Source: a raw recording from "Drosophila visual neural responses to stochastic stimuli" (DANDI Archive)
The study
The authors image neurons of the motion-detection circuit in the optic lobe of living fruit flies viewing visual stimuli. They alter ion channel expression in single cell types to ask how input timing sets the speed tuning of the direction-selective T4 (light-edge) and T5 (dark-edge) cells.

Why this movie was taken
It is one of many recordings collected to compare manipulated flies with controls. By its label (T4T5_GC6f_Mi1), this female is a genetic control: Mi1 driver, no manipulation. T4 and T5 carry GCaMP6f, brighter when calcium rises. Two-photon imaging, 930 nm. Left: fluorescence, fixed contrast. Right: dF/F against each pixel's 25th percentile in this clip, from -33.5% (black) to +252.3% (white), dim pixels damped. The clip covers 0 to 59.69 s (195 frames, each averaging 4 raw frames, about 0.31 s apart, assuming 13 Hz; the series header says 3 Hz, taken to be an error), only raw frames 1-780 of 11199. Averaging hides faster changes. What was shown during the clip, and when, is not stored; stripes or uniform flicker are probably stray stimulus light. Stored frames appear motion-corrected, so jumps or black margins may occur; bleaching is uncorrected. Scale is not recorded; orientation may be rotated or mirrored.

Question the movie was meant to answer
In control flies, does calcium in T4 and T5 change during the session, and if so where and when?

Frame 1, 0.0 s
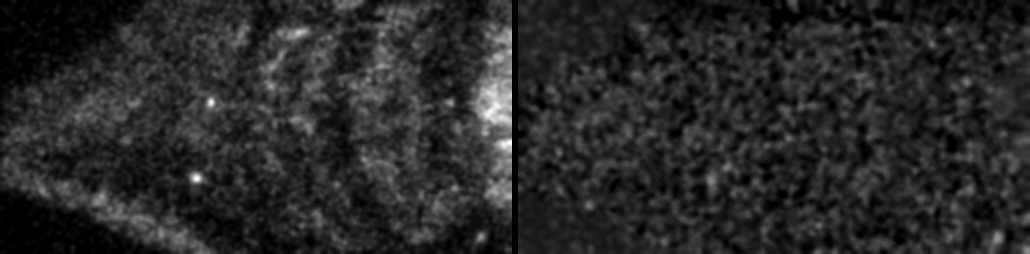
T4 and T5 are the first direction-selective neurons of the fly's motion pathway, and here both carry GCaMP6f, so fluorescence follows their calcium. From other work, T4 dendrites in the medulla collect input about light edges from Mi1 and other cells with different delays, while T5 dendrites in the lobula do the same for dark edges. Each cell fires best when an edge crosses its inputs in its preferred order, and both types send axons to the lobula plate, where four layers each receive one preferred direction (PMC5582866). Changing an input's channels should shift its timing, and perhaps the speed T4 prefers. This control fly, with Mi1 unmanipulated, supplies the normal reference.

The neurons now appear close to resting calcium. Their resting fluorescence outlines a wedge of tissue with faint curved bands, probably layered T4/T5 neurites, and a much brighter, textured region at the edge of the field, probably densely labelled neurites, because stray light would also lift the tissue-free area. I cannot assign layers with confidence. Two bright spots may be labelled processes cut in cross-section or autofluorescent granules. The dF/F map holds only fine, scattered grain, mostly photon noise, with no band or cluster of terminals raised together, so no coordinated response is evident yet.

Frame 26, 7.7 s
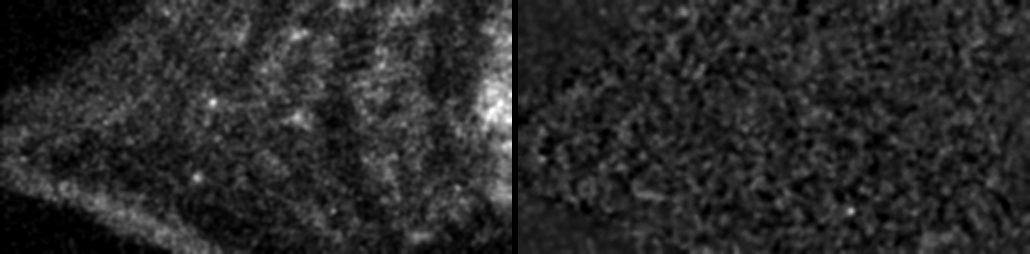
T4 and T5 stay near resting calcium through these first 7.7 s. Fibres in the tapering part of the wedge start slightly raised and settle within about a second; after that the faint curved bands of neurites keep their arrangement and brightness, and the dF/F grain reshuffles from frame to frame without any band or patch rising and staying up. The single bright point late in the interval has no precursor and is probably noise. The lower of the two compact spots loses roughly a third of its brightness over the first few seconds while the upper one keeps its level. A general loss of focus should have dimmed both, and one such spot is too little to read as falling calcium.

In other work, T4 and T5 hardly respond even to full-field flashes (PMC13211874), because they need a light or dark edge crossing their inputs in sequence. The tissue-free area also keeps a steady level, so there is no sign of the display's light changing. This quiet therefore fits a fly seeing no effective motion, though the stimulus is not recorded. Weak responses in a few cells could still be missed.

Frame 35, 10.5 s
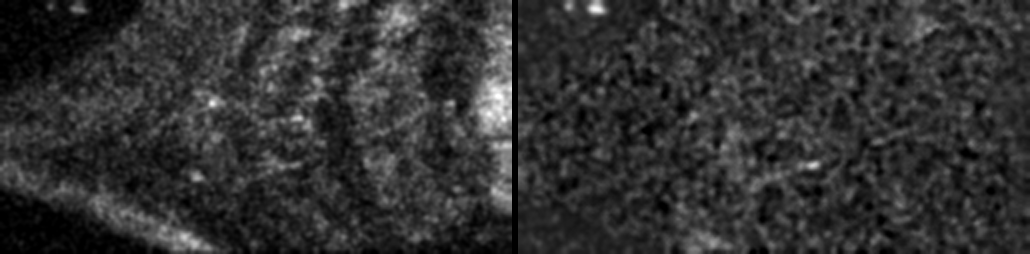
T4 and T5 begin a local calcium response just as the light reaching the fly seems to increase. From about 9 s a weak, even glow builds across the whole field, including the tissue-free area, so it is probably stray light from a brightening display rather than calcium. Above that glow, two compact spots outside the neuropil and the end of the oblique band along the tissue edge rise from about 10 s, and by 10.5 s a thin, slanting process in the middle of the neuropil stands out.

The process is continuous and neurite-shaped, as expected if calcium enters a single T4 or T5 cell that samples only a small part of visual space. The outside spots could be T4/T5 cell bodies or cell body fibres, which in other work lie in or come from the cortex beside the lobula plate (PMC6797552). A shift in depth could also bring new structures into focus, but the resting neurites keep their arrangement, and other control flies from this study show T4/T5 signals rising at this same time in their recordings. I therefore favour a visual response, probably of T4 cells to a light edge, though the stimulus itself is not recorded.

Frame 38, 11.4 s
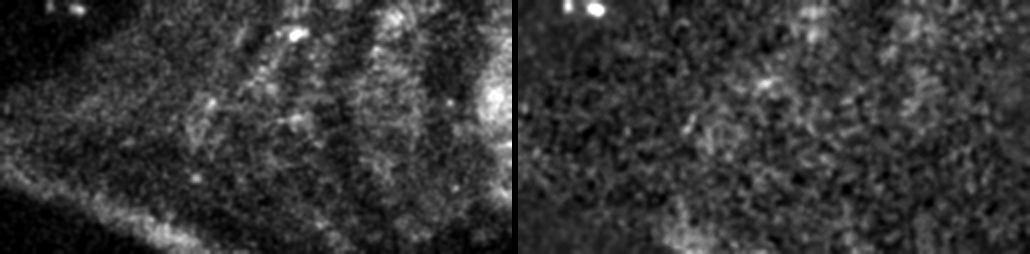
T4/T5 activity is spreading from the first few neurites into the curved bands while the display light keeps a raised level. The slanting process is strongest at 11.1 s and at 11.4 s falls to well under half of that, but a weak residue stays along it; it dims rather than disappears, which a brief calcium signal reported by GCaMP6f can do.

As it dims, other pieces of the curved neurite bands brighten, including a compact spot and a short segment beside it, and the end of the edge band reaches its peak. The spots outside the neuropil stay bright throughout. The handover from one set of processes to others fits a light edge passing over the inputs of successive cells, each of which views a small part of the visual field. Part of the flicker between neurites could still come from small movements. No layer of terminals brightens as a whole yet.

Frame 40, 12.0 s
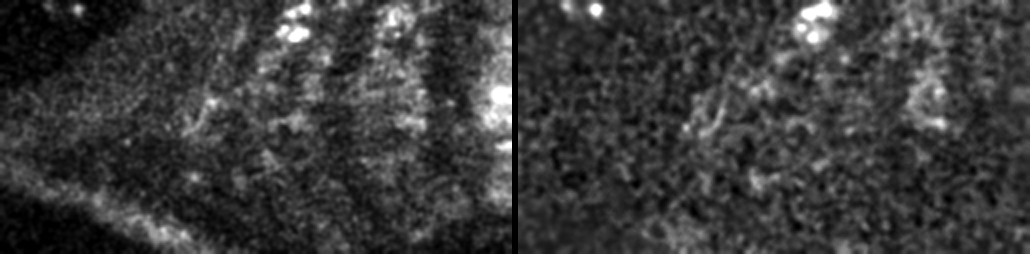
A local group of T4/T5 terminals now takes up calcium. In one curved band, a tight cluster of bouton-like swellings brightens in two steps, at 11.7 s and again at 12.0 s, when part of it reaches the top of the dF/F range. A patch of the neighbouring band also rises and forms a partial ring, and a thin process near the upper compact spot reaches its strongest signal.

The end of the edge band and, more weakly, the larger outside spot have begun to fade while these bands climb. Structures that share one plane thus peak in turn rather than together, which suits activity travelling through T4/T5 cells better than one movement of the tissue. Neighbouring terminals receive signals from nearby points in visual space, so a light edge moving across the field could drive such clusters one after another while the rest of the neuropil stays quiet. The direction of that edge cannot be read from this, because the stimulus is not recorded.

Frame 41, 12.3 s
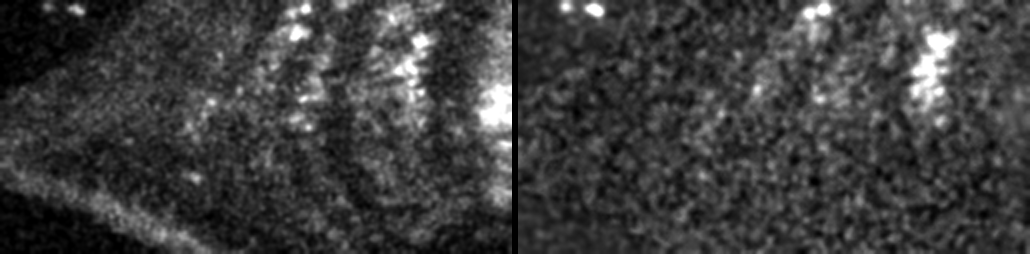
T4/T5 terminals in the neighbouring band now give the strongest calcium response so far. Where a faint partial ring stood at 12.0 s, a chain of bouton-like swellings brightens together within one 0.3 s step, and much of it reaches the top of the dF/F range. This rise is fast enough for GCaMP6f, and its restriction to one stretch of one band suggests a group of neighbouring terminals sharing a local input. The first cluster partly dims as the second rises, and the thin process fades. The very bright region beyond this band also jumps within the same step, so its neurites join the response.

The order so far, from the outside spots and edge band to the first band and then this one, looks like activity sweeping across the neuropil, as a moving light edge would drive it through the retinotopic array of T4 cells. If the bands are lobula plate layers, the two could instead prefer different directions, but that is a guess. The compact spots keep their places, which argues against a large sideways shift; a small change of depth is less easily excluded.

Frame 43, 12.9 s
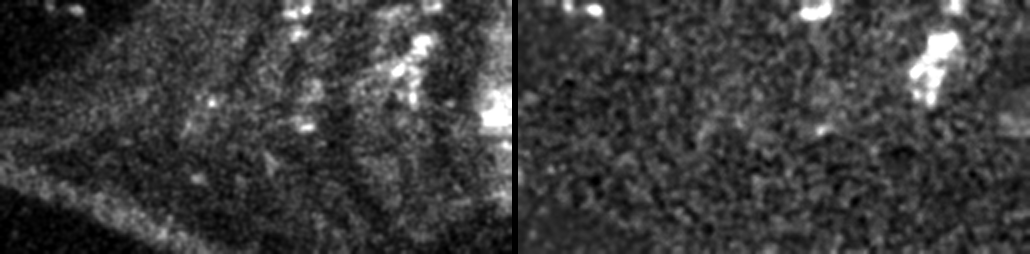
The swellings in this stretch of band hold their high signal for a further 0.6 s, as expected while calcium stays elevated in a group of neighbouring T4/T5 terminals. They fill in to an almost continuous chain at 12.6 s, the peak of the whole response. By 12.9 s the lower part has broken into separate pieces, while the upper end stays strong and a spot beyond it brightens. The active zone may thus be shifting along the band, perhaps as an edge reaches the inputs of adjacent cells, though two steps are too few to establish a direction. The core is at the top of the dF/F range, so early decay there would be hidden.

The first band is also active: swellings in its lower part form a partial ring and peak at 12.6 s, and the very bright region peaks at the same moment. Several groups of terminals are therefore active together, yet the tapering fibres and lower neuropil gain little beyond the even glow of stray light. Such a patchwork suits cells driven by particular places in visual space.

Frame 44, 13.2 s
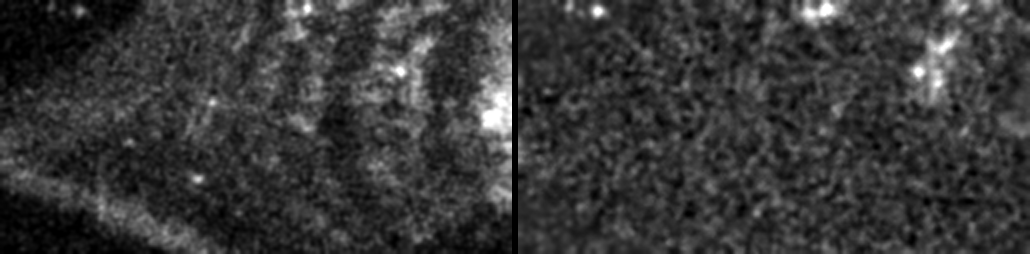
The group of T4/T5 terminals is now clearing calcium: within one 0.3 s step most of the chain falls from the top of the dF/F range to a weaker signal that keeps the same outline. Averaged over the chain, the rise above rest falls by nearly half, a partial fade in place that resembles GCaMP6f decay, although clipping in the display hides when the fall began in the core. The decline is uneven, with one compact swelling still near the top of the range while the segments around it dim, so that terminal may have been more strongly driven or still be active. The upper end has dimmed too, so my guess that activity was shifting along the band gains no support.

The spots outside the neuropil and the small spot in the other band fade over the same step, as labelled T4/T5 structures that shared the response should. No wider response follows, even though the stray glow stays high, so the cells are not following the light level itself.

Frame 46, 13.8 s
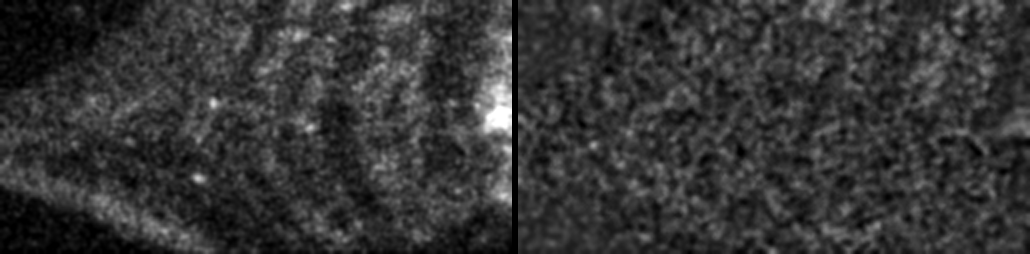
T4 and T5 return close to resting signal across the curved bands, ending a response that lasted about 2 s in the second band. The chain of terminals drops from separate bright swellings at 13.2 s to a weak residue with the same outline at 13.5 s, and by 13.8 s only a diffuse haze remains. The compact swelling that lagged behind fades with the rest, so it gives no sign of prolonged activity. The chain's signal halves roughly every 0.3 to 0.4 s, a smooth loss in place compatible with calcium clearance and GCaMP6f decay. The very bright region falls more slowly and is still raised.

The spot outside the neuropil and a bright pair at the upper end of another band fade over the same steps. Brain tissue settling back in depth could dim them together, but so would the end of shared activity, and the stray light has by now reached a plateau. The response therefore ends about when the display stops brightening, as expected if T4 cells signal a passing light edge rather than steady light.

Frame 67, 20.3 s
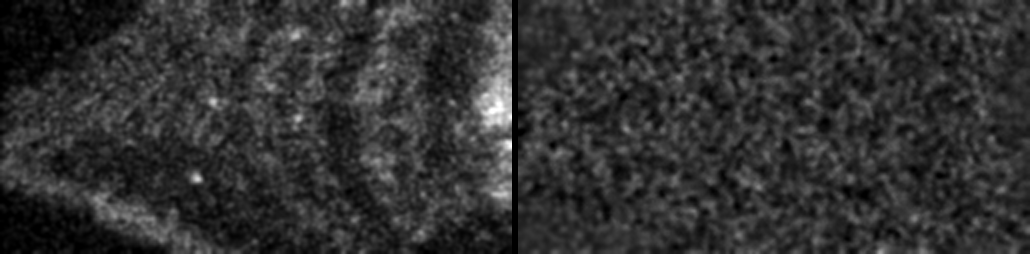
T4 and T5 stay near resting calcium in the curved bands from 14.8 to 20.3 s, and the earlier response does not recur. The last diffuse haze in the bands is gone by 14.8 s, and the very bright region loses the remainder of its rise over the following seconds. After that the dF/F map holds only changing grain, with no chain of terminals or layer rising and staying up.

The even glow stays high throughout, in the tissue and in the tissue-free area alike, so the display probably remains bright. T4/T5 quiet under steady light is informative: in other work these cells hardly respond to full-field light changes without motion (PMC13211874), and here their calcium falls back although the light persists. The slightly raised background in the bands is therefore stray light, not maintained calcium.

The lower compact spot is faint from about 16 to 18 s and recovers by 20.3 s while the surrounding neuropil is steady. If that reflects a small focus change, such a change passes here without making any band or outside spot flash.

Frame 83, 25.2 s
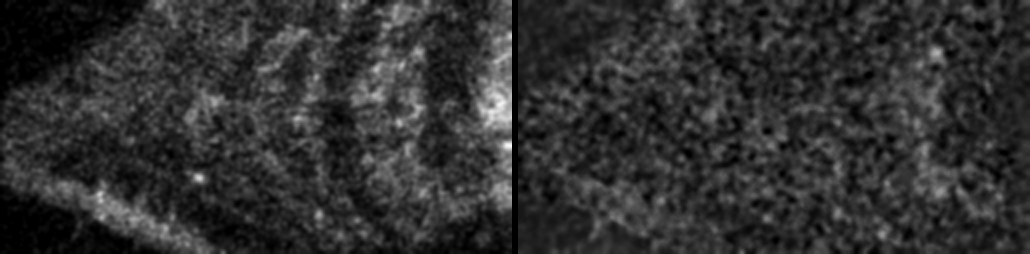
T4 and T5 stay near resting calcium until about 23.7 s, then a second response begins as the display light seems to be falling. The even glow starts to fade at about 21 to 22 s in tissue and tissue-free area alike. At 24.0 to 24.3 s the compact spots outside the neuropil flash, in the same places as during the 10 to 13 s event, and the edge band brightens next, with fine processes standing out from it into the dark surround. By 25.2 s the spots are gone while the edge band is near its peak.

At 25.2 s the curved band nearest the very bright region also gains signal along much of its length, mostly on the flank facing that region. The rise is modest and broad, unlike the earlier chain of swellings, and the first band rises much less. Because the light is decreasing, these are probably T5 cells answering a dark edge, with different cells reached in turn. A small shift of the tissue could brighten one flank of a band, but other control flies from this study also respond at about this time in their recordings, which separate movements would not explain.

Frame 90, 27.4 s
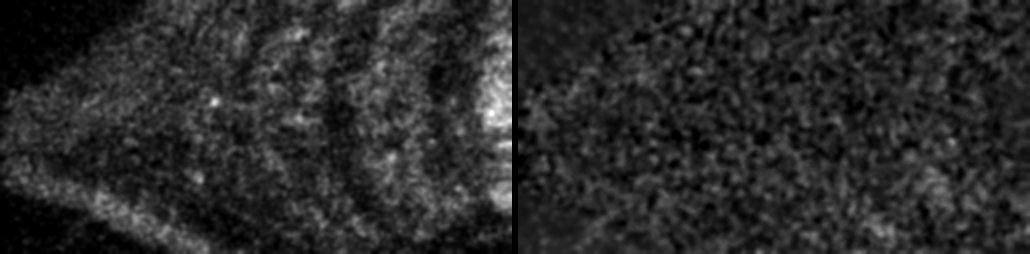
The T4/T5 terminals in the curved band nearest the very bright region hold raised calcium for about 2 s, while activity along the band moves to its lower end. The broad elevation seen at 25.2 s persists along the band and then concentrates in one patch near its lower end and a second compact piece on a neighbouring stretch of neurite, strongest at 26.5 to 26.8 s, when the patch is up by roughly 70%. They weaken in place at 27.1 s and are barely above the grain by 27.4 s, a stepwise fade compatible with GCaMP6f decay.

The edge band and its fine processes, which peaked earlier, fade more gradually over the same seconds, so these structures do not simply enter and leave focus together. The stray glow reaches its low level at about 27 s, just as the last patch fades. A dark edge sweeping across the field would produce this order, exciting T5 cells with neighbouring receptive fields one after another. Restriction to part of one band argues against all cells of a layer being driven at once.

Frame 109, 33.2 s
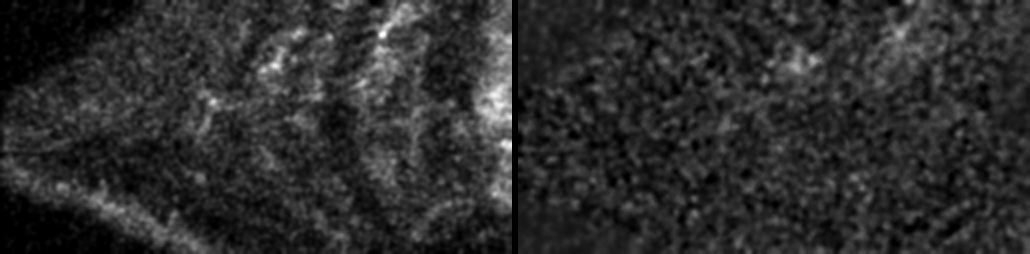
T4/T5 neurites stay near resting calcium until about 32.3 s, then small groups in two neighbouring bands begin a calcium rise. The upper end of the second band, nearest the very bright region, starts first, at 32.9 s. By 33.2 s a compact cluster of swellings in the first band and a more diffuse stretch of the second, with one bright point, stand above the dF/F grain, while the rest of both bands stays quiet and a branched process near the upper compact spot begins to stand out.

No spots have appeared in the dark area outside the neuropil, although they were among the first structures to flash in the 10 to 13 s event. The order of recruitment is thus different this time. The stray glow has been at its low level since about 28 s and is just starting to climb, so a light edge may be entering the field from another side, and T4 cells are the likelier responders.

If the bands are lobula plate layers, the two patches might be terminals viewing similar points in space but preferring different directions. That is a guess; gradual decay in place would support calcium.

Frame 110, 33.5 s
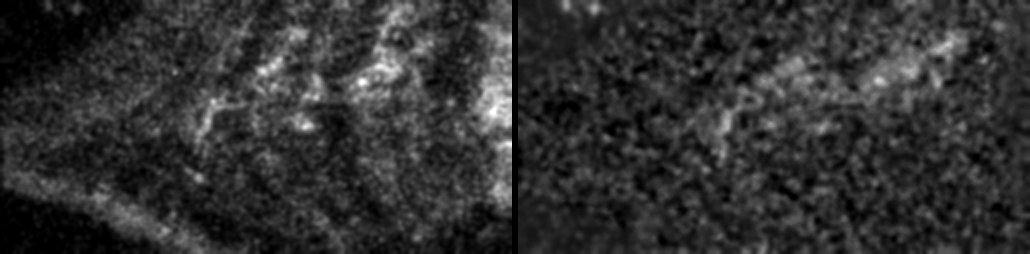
T4/T5 calcium rises quickly in both bands, and activity moves along the second one. There the bright point seen at 33.2 s no longer stands out, and within one 0.3 s step a broader stretch with a compact swelling rises further down, extending obliquely toward the very bright region. The first band's cluster spreads into a more diffuse patch, and once the rising stray glow is allowed for, it too is still gaining.

The branched process near the upper compact spot now stands out along its length in both fluorescence and dF/F, up by about 80% from rest. The spots outside the neuropil reappear in the same places as before, after the bands this time. Many separate neurites therefore brighten within about half a second, each in its own turn. That suits a light edge crossing the inputs of successive T4 cells, whose terminals keep the map of visual space. A shift in depth could make a branched neurite sharper too, but it would not readily explain why the order differs from that of the earlier event.

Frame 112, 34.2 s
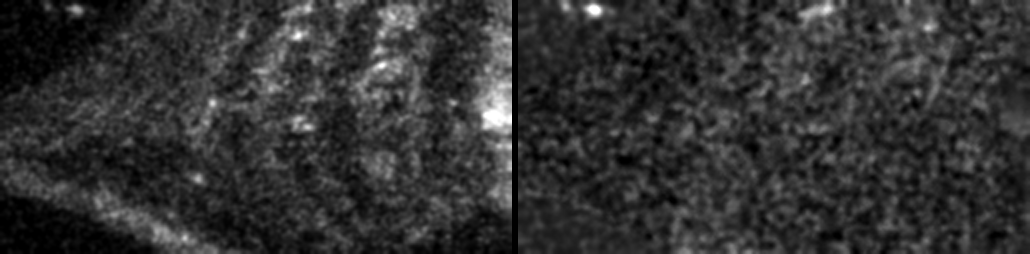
T4/T5 activity passes its peak in both bands and continues into other processes. At 33.8 s the second band is still strongly raised, but its brightest part has moved: the oblique stretch gives way to new bright points and a branched piece on the flank facing the very bright region. The first band's cluster forms a partial ring, while the branched process near the upper spot breaks up. By 34.2 s both bands are fading, leaving a faint arc and a thin process in the second.

The bright pieces change place from step to step, as they should if an edge reaches one small group of T4 cells after another; each stretch then dims over two or three steps rather than switching off. The spots outside the neuropil peak at 33.8 s, a short segment newly appears at the first band's upper end, and the very bright region rises at 33.8 to 34.2 s. The stray glow is climbing throughout, so the display is probably still brightening. A small tissue movement could add to the changing outlines, but I favour a travelling calcium response.

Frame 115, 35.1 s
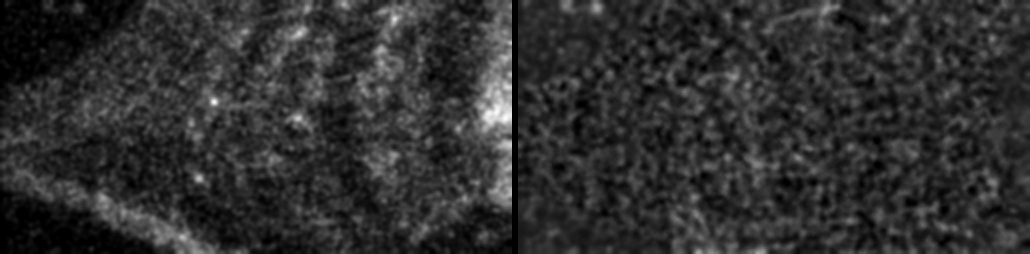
T4 and T5 are nearly back to resting calcium across both candidate bands, while the last part of the response plays out at the edge band. The second band's faint arc and thin process are lost in the grain by 34.5 s, and no new terminals rise in their place.

The main spot outside the neuropil dims over the same 0.9 s to a weak pair, a gradual fade like GCaMP6f decay. The end of the edge band, by contrast, only reaches its peak now, at about 34.8 s. In the 10 to 13 s event this same structure was among the first to respond and the second band among the last; now the order is roughly reversed. The simplest reading is a light edge crossing the field in a different, perhaps opposite, direction, though the stimulus is not recorded. At the first band's upper end, the short segment changes from a compact patch to a bent piece, then to a slender oblique process by 35.1 s, so neighbouring neurites there may take over from one another, or the outline may be altered by slight movement.

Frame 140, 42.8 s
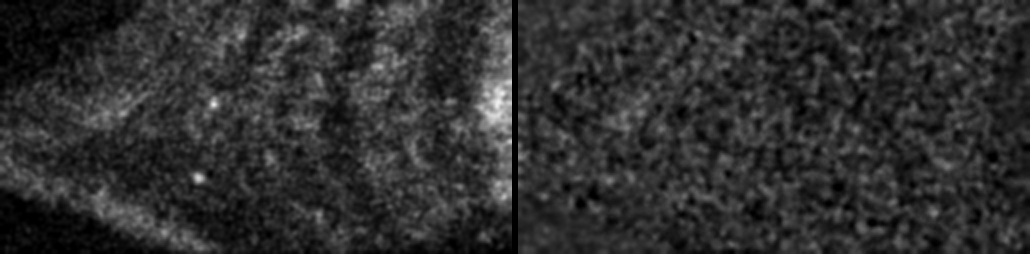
T4 and T5 stay near resting calcium in the curved bands from about 36 to 42.8 s, with no cluster of terminals rising and persisting. The slender process at the first band's upper end and the spots outside the neuropil fade by 36.3 s, and the end of the edge band follows. The even glow meanwhile reaches a plateau by about 37 s and stays there in tissue and tissue-free area alike, so the display probably remains bright. As after the first event, the bands do not respond to that steady light.

The one new feature is a faint, diffuse streak in the tapering part of the wedge, away from the bands, with a weaker patch further along the wedge in line with it. It is clear in fluorescence from about 41.5 s and still present at 42.8 s, with only a modest rise in dF/F. It could be a weak calcium rise shared by a bundle of T4/T5 fibres, or a bundle entering focus. The spots outside the neuropil stay dark and the bands do not brighten, but the tissue is displaced very slightly at this time, so I cannot choose between them.

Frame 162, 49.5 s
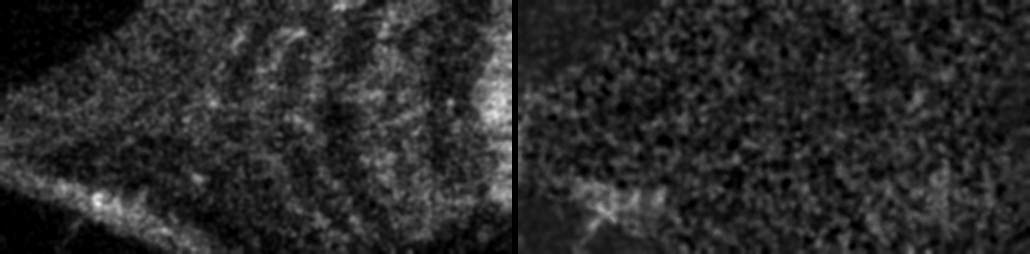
A small group of T4/T5 terminals in the band nearest the very bright region has a brief calcium rise, peaking at 46.2 to 46.5 s as the display light falls again. Several swellings climb from about 45.5 s, reach roughly 70% above rest, then fade in place over the next second and are gone by 47.7 s, a smooth course that fits GCaMP6f. The first band hardly changes. The spots outside the neuropil join at 46.5 s and peak near 47 s, and the edge band brightens from 48.0 s, with crossing processes reaching into the dark surround by 49.5 s. Meanwhile a weak haze starts at the lower end of the same band.

The stray glow falls from about 44 s, so these are probably T5 cells driven by a dark edge, with successive structures reached in turn. Other control flies from this study also respond around 46 to 47 s of their recordings. Small movements may contribute, but they are unlikely to set that timing.

The streak in the tapering part narrows to a thin line at 44.0 s and fades over the next second, then briefly returns near 46.8 s, so activity in a fibre bundle is possible.

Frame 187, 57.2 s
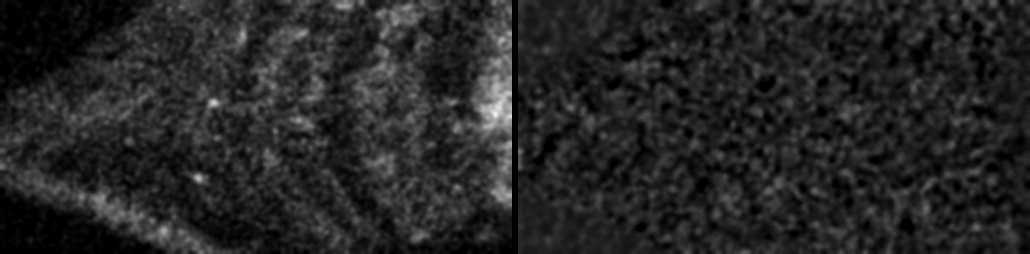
A small group of T4/T5 terminals at the lower end of the band nearest the very bright region has a local calcium rise and then clears it in place. The haze there at 49.5 s grows to a distinct patch that is almost twice its resting brightness at 50.2 s, stays high to about 51.4 s, shrinks to a smaller compact swelling by 52.0 s and is lost in the grain by 53.5 s. The upper part of the same band rises weakly around 50 s, and a small piece on the neighbouring neurite brightens too.

This is the same end of the band that responded late in the 25 to 27 s event, again after the outside spots and edge band and again as the stray glow nears its low level. The repeat supports a dark edge reaching the same T5 receptive fields at the end of its path. The fibres at the edge band are mostly gone by 50.8 s, with small remnants until 53.5 s.

From 54.8 to 57.2 s T4 and T5 stay near rest while the light stays low, with no layer-wide response.

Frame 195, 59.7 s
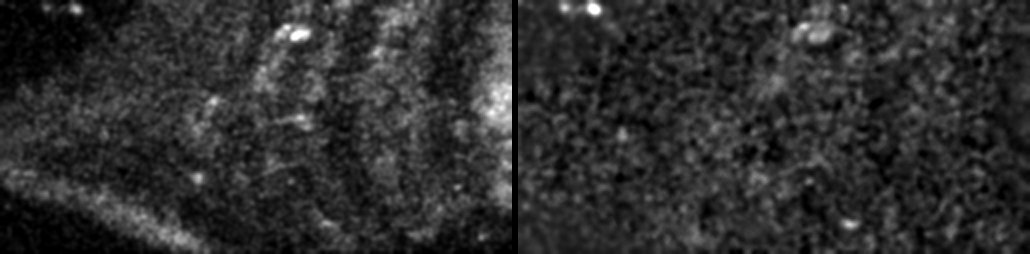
T4 and T5 stay near resting calcium until about 58.2 s, then a new response begins as the stray glow climbs again. Spots flash outside the neuropil at 58.5 s, the end of the edge band follows at 58.8 s, and a pair of swellings at the first band's upper end rises from 59.1 s and roughly doubles its brightness by 59.7 s, when a diffuse stretch further down that band, thin processes and an isolated lower spot also rise. This repeats the opening order of the 10 to 13 s event, so a light edge may be crossing the same T4 receptive fields in the same direction. The rest of the response and its decay fall beyond the clip.

Over this first minute, the control T4 and T5 neurons show brief, local responses at each rise and fall of the display light and quiet while it is steady, with no sustained, layer-wide calcium rise. Separate timing in the bands, and matching times in other control flies, make visual drive much likelier than brain movement. Without the stimulus record, this clip alone cannot serve as a measure of normal motion tuning.

